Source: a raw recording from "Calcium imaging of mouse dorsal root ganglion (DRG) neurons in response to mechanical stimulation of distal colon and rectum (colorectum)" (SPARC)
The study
The authors remove mouse colorectum with spinal nerves and T12 to S1 DRGs still attached, keep them in 32-34°C Krebs solution, and record sensory neurons while the colorectum is distended, sheared by fluid flow or exposed to chemicals. The collection was made to characterise the chemosensitivity of colorectal afferents and where they lie in the thoracolumbar and lumbosacral ganglia.

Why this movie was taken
It is one recording of many, of the S1 ganglion of a female mouse (29.9 weeks, saline group). The stimulus, read from the file name, is probably graded distension (steps from 15 to 60 mmHg); onset times are not recorded. VGLUT2 neurons express GCaMP6f (brighter when calcium rises); widefield. Only a small share of a ganglion's neurons serve the colon. Top: fluorescence as deposited, reduced in size. Bottom: same field, aligned, each spot's rise over its baseline relative to its surroundings (black none, white 4%), lightly smoothed; it hides field-wide changes, and focus shifts, movement or debris can light it up. Rings or crescents when tissue shifts are probably dust. 175 frames, one in 12 of 2100, so brief events can be missed; no time stamps (complete recordings of this series last about 30-35 s). Scale unknown.

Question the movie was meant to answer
Do any neurons in this ganglion change their calcium signal during the recording, and if so which, when and for how long?

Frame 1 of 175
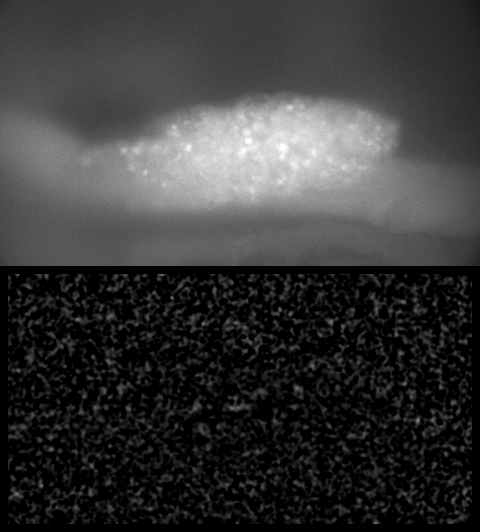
The S1 ganglion holds the cell bodies of sensory neurons whose axons split, one branch running out through the spinal nerve and the other toward the spinal cord. It appears as a swelling packed with round GCaMP6f-expressing somata, continuous at both ends with dimmer nerve or root. In other work, S1 colorectal afferents travel mainly in the pelvic nerve. Stretch of the gut wall opens mechanically gated channels in their endings, spikes travel toward the cord, and those that invade the soma open voltage-gated calcium channels. Calcium entering there binds GCaMP6f, so a soma's brightening reports firing that began in the colon, and its slower decay reflects calcium clearance and the indicator's kinetics. The probable distension steps should therefore pick out a few neurons, those with stretch-sensitive endings in the colorectum, while neighbours serving skin, muscle or other viscera stay quiet.

At this moment no neuron stands out as active: the relative-change map shows only fine speckle, no stronger over the ganglion than over the surrounding tissue. The somata that look bright in the raw fluorescence probably differ in indicator expression, resting calcium or depth, since blurred light from deeper cells adds to a widefield image. Steady brightness alone cannot identify a colonic afferent; a change over time is needed.

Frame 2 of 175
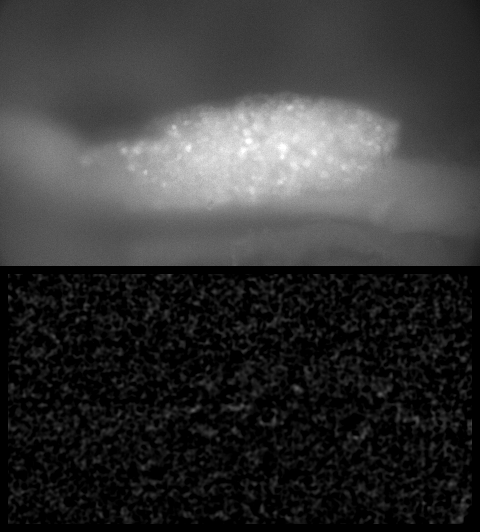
The ganglion's neurons stay at rest over this interval, with no soma brightening clearly above the flicker. A few faint patches and short arcs in the relative-change map lie over the ganglion, well under the 4% ceiling. They are probably dust on the optics rather than cells filling with calcium: each is a thin crescent rather than a whole round cell body, and the same crescents sit at the same places in another recording of this ganglion.

If this recording lasts about as long as others in the series, the two frames are roughly 0.2 s apart. In a similar preparation, GCaMP6f in DRG somata took 1-2 s to return to baseline (PMC6513768), so a strong discharge in between would probably have left a visible glow; a single spike could have gone unseen. Either distension has not begun, or the pressure is still below threshold for the afferents in view; with no onset time, the frames cannot say which.

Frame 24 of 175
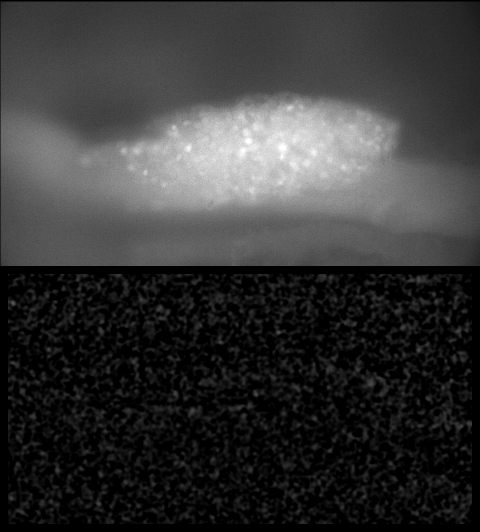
The S1 neurons remain at rest, about 4 s further on if this recording has the usual length. No soma brightens as a whole and then fades, as it would if a train of spikes had let calcium in. The crescents over mid-ganglion and toward the blunt end keep their places until about the last half second, then weaken as the whole ganglion moves slightly. Marks that change with tissue position and keep a crescent shape fit dust on the optics, not firing.

That small movement, at the very end of the interval, is the first event here that could come from the gut: a colon filling with fluid would pull on its attached nerve. Bath flow or handling could do the same. If a distension step has begun, any colorectal afferents in view have not yet loaded detectable calcium; others could lie too deep to resolve. The quiet before the shift therefore serves as a resting reference, without showing that these neurons are insensitive to distension.

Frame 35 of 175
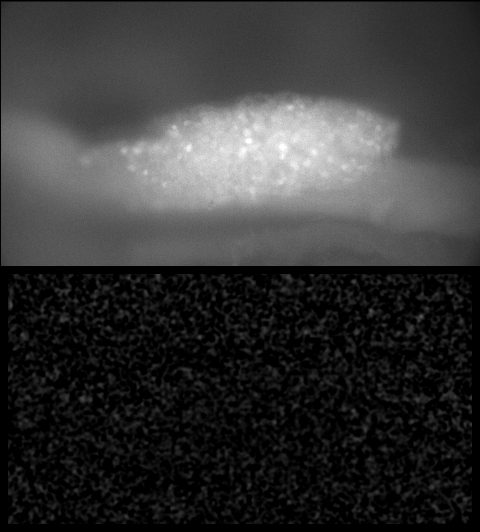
The S1 neurons stay quiet through roughly another 2 s, assuming the usual recording length. No soma rises above the flicker and holds its signal as calcium-loaded GCaMP6f would. The ganglion keeps the slightly displaced position it reached at the end of the last interval, so whatever moved it is being maintained rather than passing as a brief jolt. The crescents of dust stay faint with it.

A maintained shift would fit a colon held at a new pressure, though nothing here reports pressure directly. If the gut is being stretched, the first 2 s recruit no detectable soma, as expected when the step is below threshold or drives only sparse spikes. The quiet also argues against strong, sustained spontaneous discharge in the resolved cells at this time, such as injured axons might produce after dissection.

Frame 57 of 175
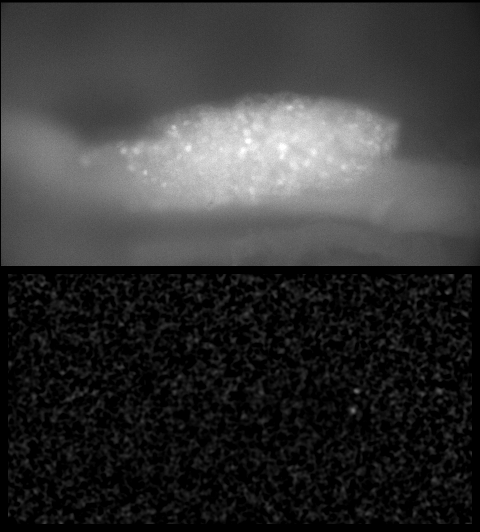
Two small neighbouring somata near the blunt end of the ganglion become the first candidates for active neurons. The one nearer the convex margin lights within about 0.4 s of the previous note (assuming the usual length), peaks about 0.4 s later at roughly 2.5% above its surroundings and is nearly gone about 1 s after it began. It shows again faintly near 2 s, is lost, and relights just before this frame. In a similar preparation one spike raises soma fluorescence by 3% or more and clears within 1-2 s (PMC6513768), so each flash may be only one or a few spikes. The deeper neighbour starts about 1.7 s into the interval, builds slowly for about 2 s and is fading slightly by now, as low-rate firing that loads calcium faster than it is cleared would do.

Both changes are also measurable in raw fluorescence and keep a round, fixed shape, unlike the thin arc below them, which is probably dust.

The ganglion slips part of the way back about midway and is displaced again about 0.3 s before this frame, just as the marginal cell relights. That coincidence would fit a newly applied stretch, but the deeper cell builds across the shift back without following it, so spontaneous firing remains possible. The other resolved somata stay quiet, consistent with sparse colonic innervation.

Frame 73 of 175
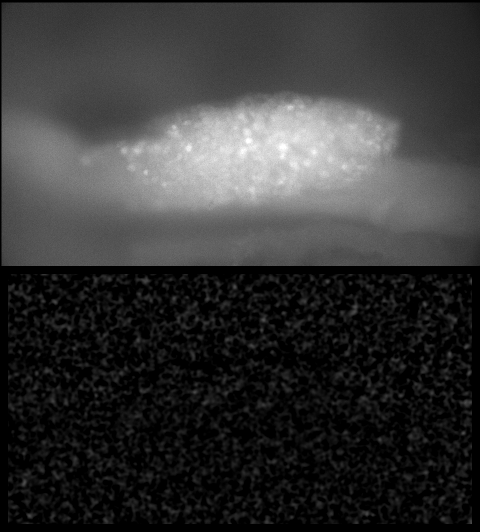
Both candidate neurons near the blunt end return to baseline, with different time courses. The deeper soma, already past its peak, fades gradually and flickers weakly until about 1.7 s into the interval (assuming the usual length). Its neighbour nearer the convex margin holds a steady, slightly stronger glow for about 1.3 s, then drops to the flicker within about another 0.4 s. Neither has relit in the frames sampled by now, about 3 s on.

A plateau that ends abruptly in one cell beside a slow decline in the other strengthens the case for firing: a shift of tissue or focus would more likely have changed such close neighbours together, and the ganglion keeps the same displaced position while both fade. Probably each cell's spikes stopped or became sparse, so pumps and mitochondria cleared its calcium and GCaMP6f dimmed.

If the maintained displacement means that the colon is still being held distended, the marginal cell fired for only the first 2 s or so of it and then adapted; a spontaneous burst that happened to end here would look the same. No other soma takes over, so no wider recruitment is evident.

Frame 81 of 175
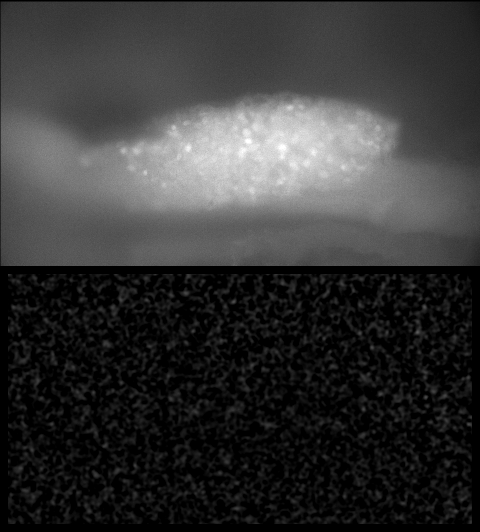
The S1 neurons stay at rest for roughly another 1.4 s, assuming the usual recording length. Neither candidate near the blunt end relights, and no other soma rises above flicker that is just as strong outside the ganglion. The earlier activity therefore looks like a short run of flashes in one cell and a single slow rise in its neighbour, rather than the start of steady firing or a regular rhythm.

With GCaMP6f back near baseline, calcium in these two cells has probably been cleared, so a fresh burst of similar size should be visible again. In the last two frames the ganglion starts to slip back from the position it has held for about 4.6 s. In this group's published protocol each pressure step lasts 5 s (PMC6513768), so the held displacement may mark one distension step now being released. If so, neither cell sustained a detectable discharge through it, as a slowly adapting afferent would be expected to do. Isolated spikes, or a change shared across the whole ganglion, could still escape this view.

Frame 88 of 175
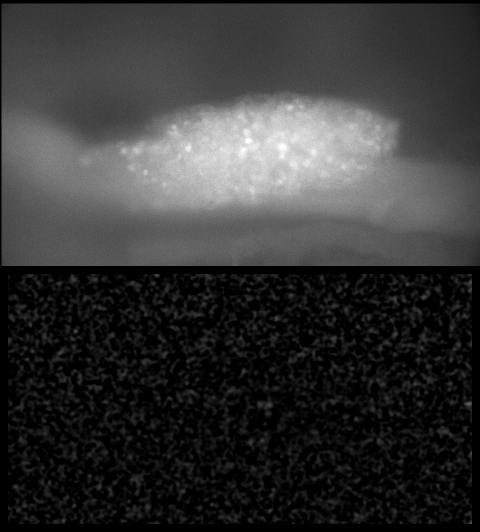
The S1 neurons stay near resting calcium for roughly another 1.4 s, assuming the usual recording length. Neither earlier candidate near the blunt end relights, which extends their silence and shows that the ganglion's return to its less displaced position does not itself light them.

At the very end the ganglion moves again, further than before, as the widened blank margin left by alignment shows. A faint cluster appears among the bright somata of mid-ganglion at the same moment, barely above the flicker; it has no round cell body and is better explained by the shift than by spikes loading a soma.

The ganglion has now been displaced three times, roughly 6 s apart, with each hold so far lasting close to 5 s and the latest movement the largest. That pattern resembles graded distension in 5 s steps (PMC6513768), with the filling colon tugging on its nerve, so this is probably the start of a third, higher pressure step. The pressure itself is not recorded. No afferent is clearly recruited with it so far.

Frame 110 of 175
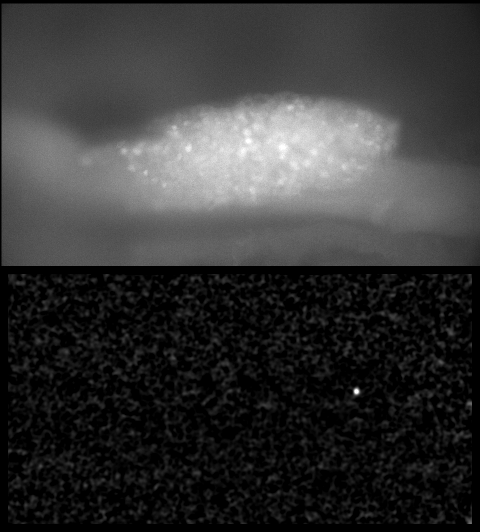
One neuron near the blunt end of the ganglion is now clearly active, and its calcium is building up. It is the same soma as the earlier candidate nearer the convex margin, because its glow returns to the same place. It flashes faintly about 0.8 s after the ganglion's latest displacement (assuming the usual length), dims for about 0.4 s, then climbs in uneven steps until its centre reaches the 4% ceiling. The glow stays round, compact and fixed, and the soma becomes more distinct in raw fluorescence, about 5% above its surroundings.

In a similar preparation one spike adds 3% or more, and spikes more often than about once every 2 s begin to sum (PMC6513768). The stepwise climb therefore need not mean a high firing rate; a few spikes per second or fewer, arriving before the last calcium is cleared, could produce it.

If the displacement marks a distension step, this cell starts firing soon after it and keeps loading while it is held, as a stretch-sensitive colorectal afferent would. Spontaneous firing could still coincide. Its former partner, deeper in the ganglion, stays silent, so the two are not driven alike. The mid-ganglion streaks are crescents that reappear with the shift and are probably dust.

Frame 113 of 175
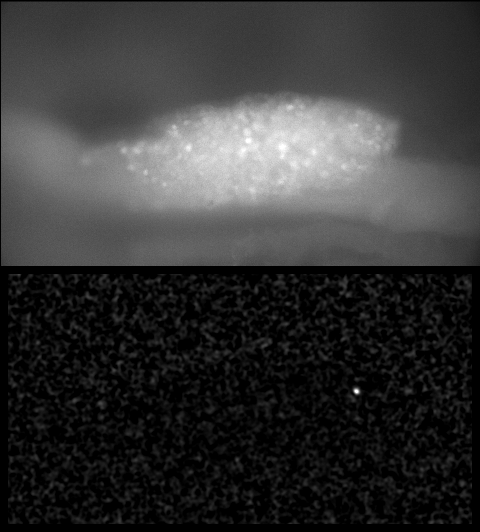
The active neuron near the blunt end holds its calcium high for roughly another half second (assuming the usual length). Its glow stays round and fixed, with its centre at the 4% ceiling, so the climb has given way to what looks like a plateau, though changes above the ceiling are hidden. Raw fluorescence suggests a brief peak of about 7-8% above the surroundings just after the previous note, easing to about 5% by now. Calcium is therefore probably starting to clear, or spikes are arriving a little less often.

The ganglion begins to move back from its displaced position in the last frame or two, about 4.7 s after it was pulled away. If that marks the release of a distension step, the cell's easing coincides with it; a chance pause in irregular firing would look the same over so short a time.

No other soma joins it. The faint arcs below this cell and the mid-ganglion streaks are probably dust, because they follow the tissue's position rather than any cell's calcium. If the colon is being stretched, recruitment visible here is still limited to this one neuron.

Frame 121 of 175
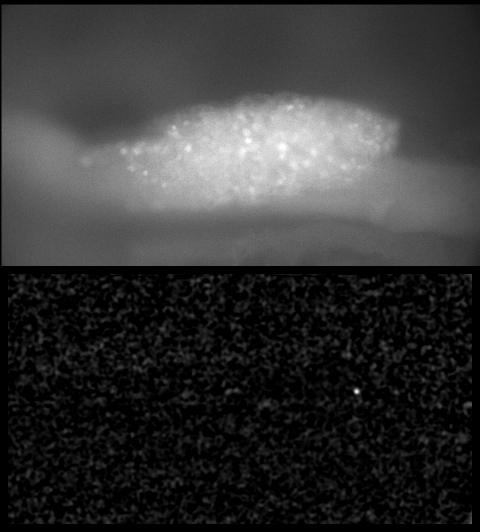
The active neuron near the blunt end loses much of its calcium signal and then regains it, so its firing probably slows or pauses and then resumes. Its glow dims from the plateau to a faint spot in roughly 0.5 s (assuming the usual length), then climbs over the next 0.9 s or so, unevenly, until its centre is again close to the 4% ceiling. The loss fits calcium being cleared while few spikes arrive; the recovery fits new spikes outpacing that clearance.

The loss follows the ganglion's return toward its undisplaced position, as it would if a stretched ending had been released. The recovery, however, begins about 0.6 s before the ganglion is pulled away again at the end of the interval, to its largest displacement yet. So the cell restarts without a visible new pull, and the maintained discharge is not simply switched by the probable distension steps.

A focus change is an unlikely cause, because neighbouring bright somata do not dim and recover with it. No neighbour joins it; the faint mid-ganglion streaks return with the latest shift because they are probably dust.

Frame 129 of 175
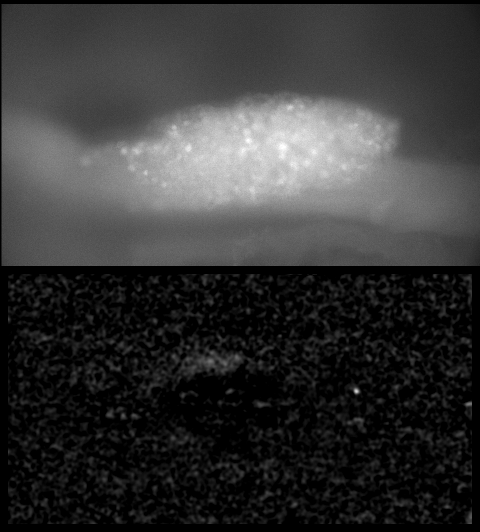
The active neuron near the blunt end stays loaded with calcium, but its level dips and partly recovers again, so its firing is probably uneven rather than steady. Its glow is strongest just after the previous note, weakens over the next 0.5 s or so (assuming the usual length), then regains much of its strength within about another 0.6 s without reaching its earlier peak. A second dip fits single spikes or small groups of spikes separated by gaps, with calcium partly cleared between them. The ganglion keeps one displaced position throughout, so movement does not explain the dip; the thin arc just below the cell is probably dust that shows while the tissue is shifted.

The broad hazy patch by the convex margin is not a recruited group of neurons. It is many somata wide, has no round cell bodies, and borders a dim zone that enters from the lower side below the blunt end and sweeps across the ganglion within about a second, probably drifting out-of-focus debris. That shadow could also mask weak responses mid-ganglion. No other soma clearly joins in.

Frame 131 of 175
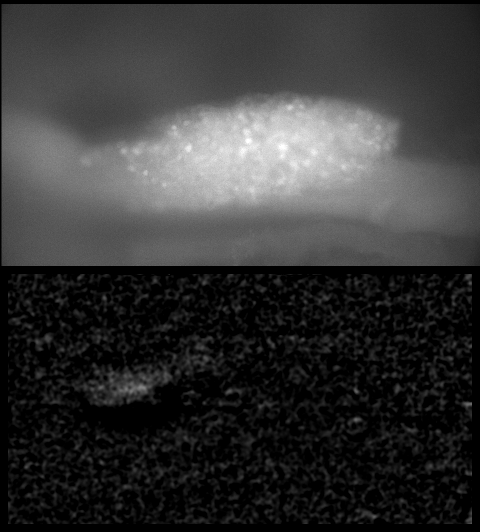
The active neuron near the blunt end loses most of its calcium signal, probably because its firing slows sharply or pauses again. Its round glow is clearly weaker after about 0.2 s (assuming the usual length) and by about 0.4 s is only a faint speck, roughly as low as in its first deep dip. A fall that fast is plausible for a small soma clearing calcium through GCaMP6f, and fits spikes or short bursts separated by gaps. The ganglion holds its position while this happens, so displacement is unlikely to cause the loss; the arc just below the cell, now more like a partial ring, is probably dust. Only a later return would distinguish a pause from the end of the discharge.

No other soma takes over. The hazy patch and its dark partner slide along the ganglion to the tapered end within the same 0.4 s, dimming the cells there in raw fluorescence. That travel supports drifting debris rather than a wave of neuronal recruitment, and now hides weak responses at that end.

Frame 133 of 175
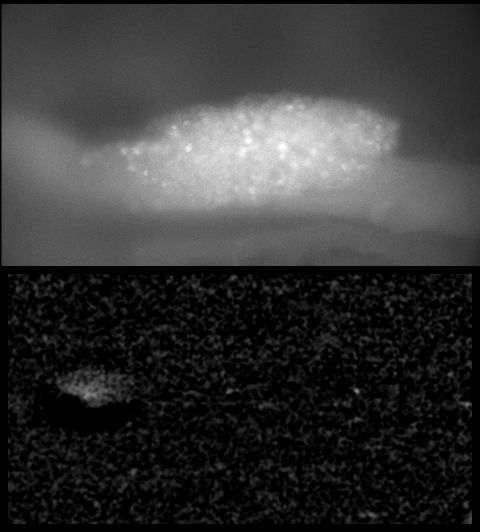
The active neuron near the blunt end begins to regain signal, so the last loss was probably a pause or slowing of its firing rather than the end of the discharge. It is still only a faint speck after about 0.2 s (assuming the usual length), then brightens at the same spot by about 0.4 s, though it remains small and well short of its earlier peak. One spike or a few, reloading a partly cleared soma, would do this.

The partial ring below it weakens a little as the soma brightens, but it is probably dust and says nothing about this cell; the ganglion keeps its displaced position throughout. The rise is still small and needs to persist before it counts as resumed firing.

No other soma joins in. The hazy patch and its dark partner keep sliding along the tapered end toward the attached nerve, crossing cell bodies and nerve alike, which further supports drifting debris over neuronal activity.

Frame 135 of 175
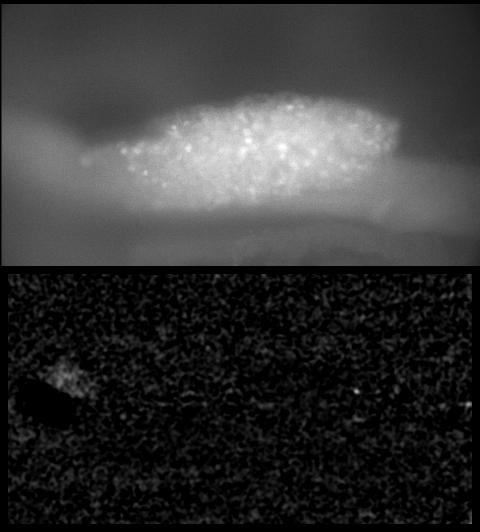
The active neuron near the blunt end keeps and slightly extends its regained calcium, so its firing has probably resumed rather than ended. Its glow stays round and fixed for about another 0.4 s (assuming the usual length), with a small, brighter centre but still less extensive than at its earlier peak. Continuing spikes, even at a low rate, could hold the soma at this level. The ganglion has not moved, so the recovery is unlikely to come from a shift.

No other soma is clearly recruited. The hazy patch and its dark partner shrink and slide onto the attached nerve, and cells at the tapered end come back into clearer view in raw fluorescence. A faint spot there is barely above flicker and shifts between frames, so it fits the passing debris better than firing.

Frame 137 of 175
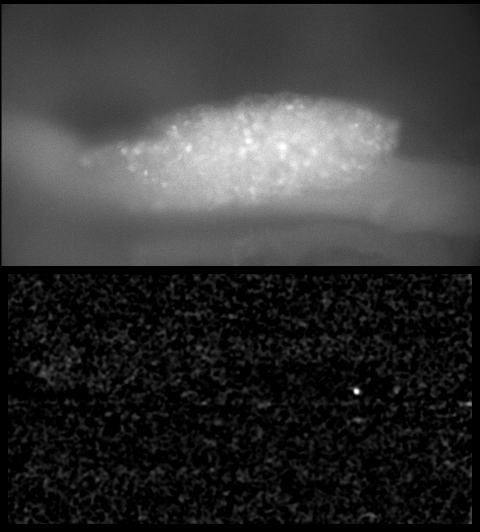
The active neuron near the blunt end reloads with calcium, so its firing has resumed and probably intensified rather than merely lingering. Its round glow brightens over roughly 0.4 s (assuming the usual length), mostly in the first step, until its centre is again at the 4% ceiling. Entry through voltage-gated channels must be outpacing clearance, as one or more new spikes on top of the remaining calcium would cause. The ganglion still holds its displaced position, so the preceding dip was more probably a true pause than a shift. Repeated loss and recovery in one cell suggests irregular discharge, from either a stretched ending or spontaneous firing.

No other soma clearly joins it; a faint spot at the ganglion's blunt edge barely exceeds flicker and could be a displaced margin. The hazy patch and its dark partner fade out along the attached nerve, leaving no lit cells behind at the tapered end, as passing debris would.

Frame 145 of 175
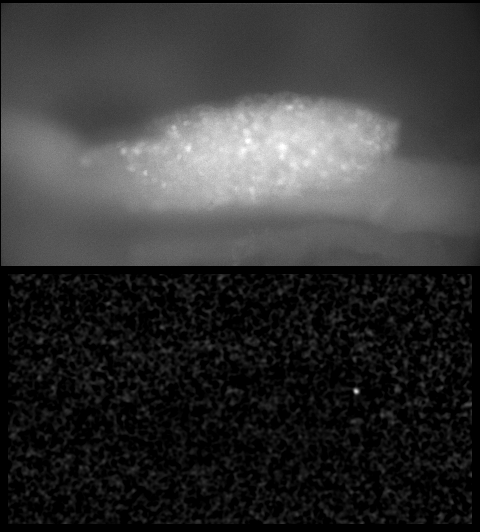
The active neuron near the blunt end goes through two more cycles of calcium loss and recovery, so its discharge probably continues unevenly. Its glow falls to less than half its strength by about 0.6 s (assuming the usual length), regains most of it over the next 0.4 s or so, weakens again over another 0.4 s and is recovering at the end. Clearance during a gap between spikes or short bursts, followed by new calcium entry, would do this.

The recent dips have come roughly 0.8 to 1.7 s apart, which is irregular rather than a fixed rhythm. If each recovery is one spike or a small group, this afferent is firing at only about one event per second. Tissue movement is unlikely to make these dips: through the long run of them the ganglion kept one displaced position, and neighbouring bright somata did not dim and recover together with this cell. The ganglion starts to return only in the last frame or two, about 4.7 s after it was pulled away, probably as the largest distension step is released. The thin mid-ganglion arcs fade then because they are dust that shows only while the tissue is shifted.

No other soma joins in, and the tapered end settles to flicker after the debris passes.

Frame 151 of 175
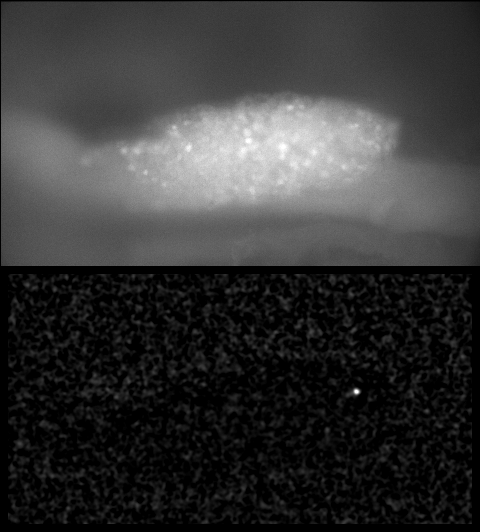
The active neuron near the blunt end now holds a high calcium load without a deep dip, so its firing has probably become more frequent, with calcium entry close to balancing clearance. Its glow strengthens within about 0.2 s (assuming the usual length), then stays round and fixed with its centre at or near the 4% ceiling for about another second; in raw fluorescence the soma fluctuates around 4-6% above its surroundings.

This rise comes just as the ganglion returns from its largest displacement and then stays still. If that return marks the release of the last and highest distension step, the cell fires more after the stretch than during it. An afterdischarge would do that, and so would firing unrelated to the stimulus; a simple stretch response that stops with the pressure would not.

A faint extension beside the soma in the last frame is too weak and brief to count as a second cell. No other neuron joins in.

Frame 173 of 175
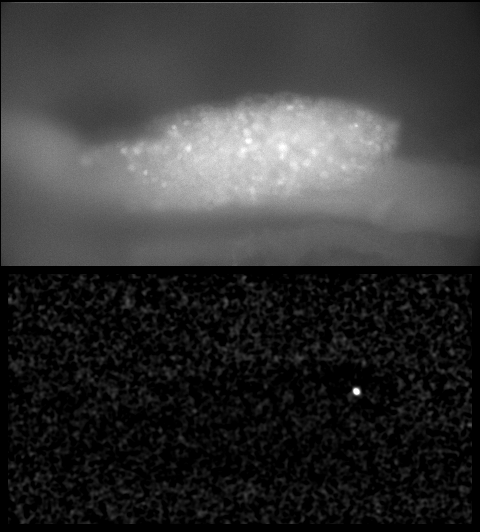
The active neuron near the blunt end clears almost all its calcium and then reloads, so its firing probably nearly stops and returns stronger. Its glow holds for about 1.1 s (assuming the usual length), then shrinks until it is lost in the flicker about 2.5 s into the interval. It relights abruptly within about 0.4 s, hesitates, and reaches a broad 4% centre roughly 1.3 s after the trough, with a distinct bright soma in raw fluorescence, almost 10% above its surroundings.

The first part of this fall takes about 0.6 s to halve, only a little slower than the earlier dips. The trough is deeper mainly because no new spikes interrupt clearance, so the same calcium-handling explains both, and irregular firing fits better than a change in the cell. The ganglion barely moves meanwhile, so displacement does not explain it.

This strongest burst comes about 4 s after the ganglion's last return, with no new pull visible. A delayed afterdischarge is possible, but spontaneous firing needs no extra assumption. This one neuron has now been intermittently active for roughly 15 s, after its own earlier flashes; its deeper neighbour responded once, early, and stays silent. No other soma clearly joins it.

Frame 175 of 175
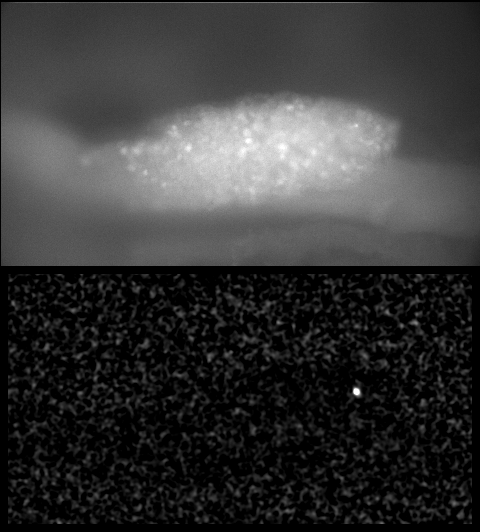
The active neuron near the blunt end is still loaded with calcium when the recording stops, so its last burst has no visible end. Its round glow keeps its centre at the 4% ceiling for about another 0.4 s (assuming the usual length), and in raw fluorescence the soma stays steady at about 10% above its surroundings, its highest level of the recording. Flicker coarsens in the last frame inside and outside the ganglion alike, probably because less smoothing is possible at the end. There is no sign yet of clearance; spikes are probably continuing or have only just ceased.

Across the movie, then, two neighbouring neurons change. One flashes from about 7 s, falls silent, and is active again intermittently for its last 16 s or so; the other rises once, weakly, between about 8 and 13 s. So few responders fit sparse colonic innervation of S1. The ganglion's four graded shifts probably mark the distension steps: the main cell was quiet before the first three and lit during each, but then fired on through the gap and most strongly after the last. A link to stretch is therefore possible but not a faithful one, and weak, deep or field-wide responses may have been missed.

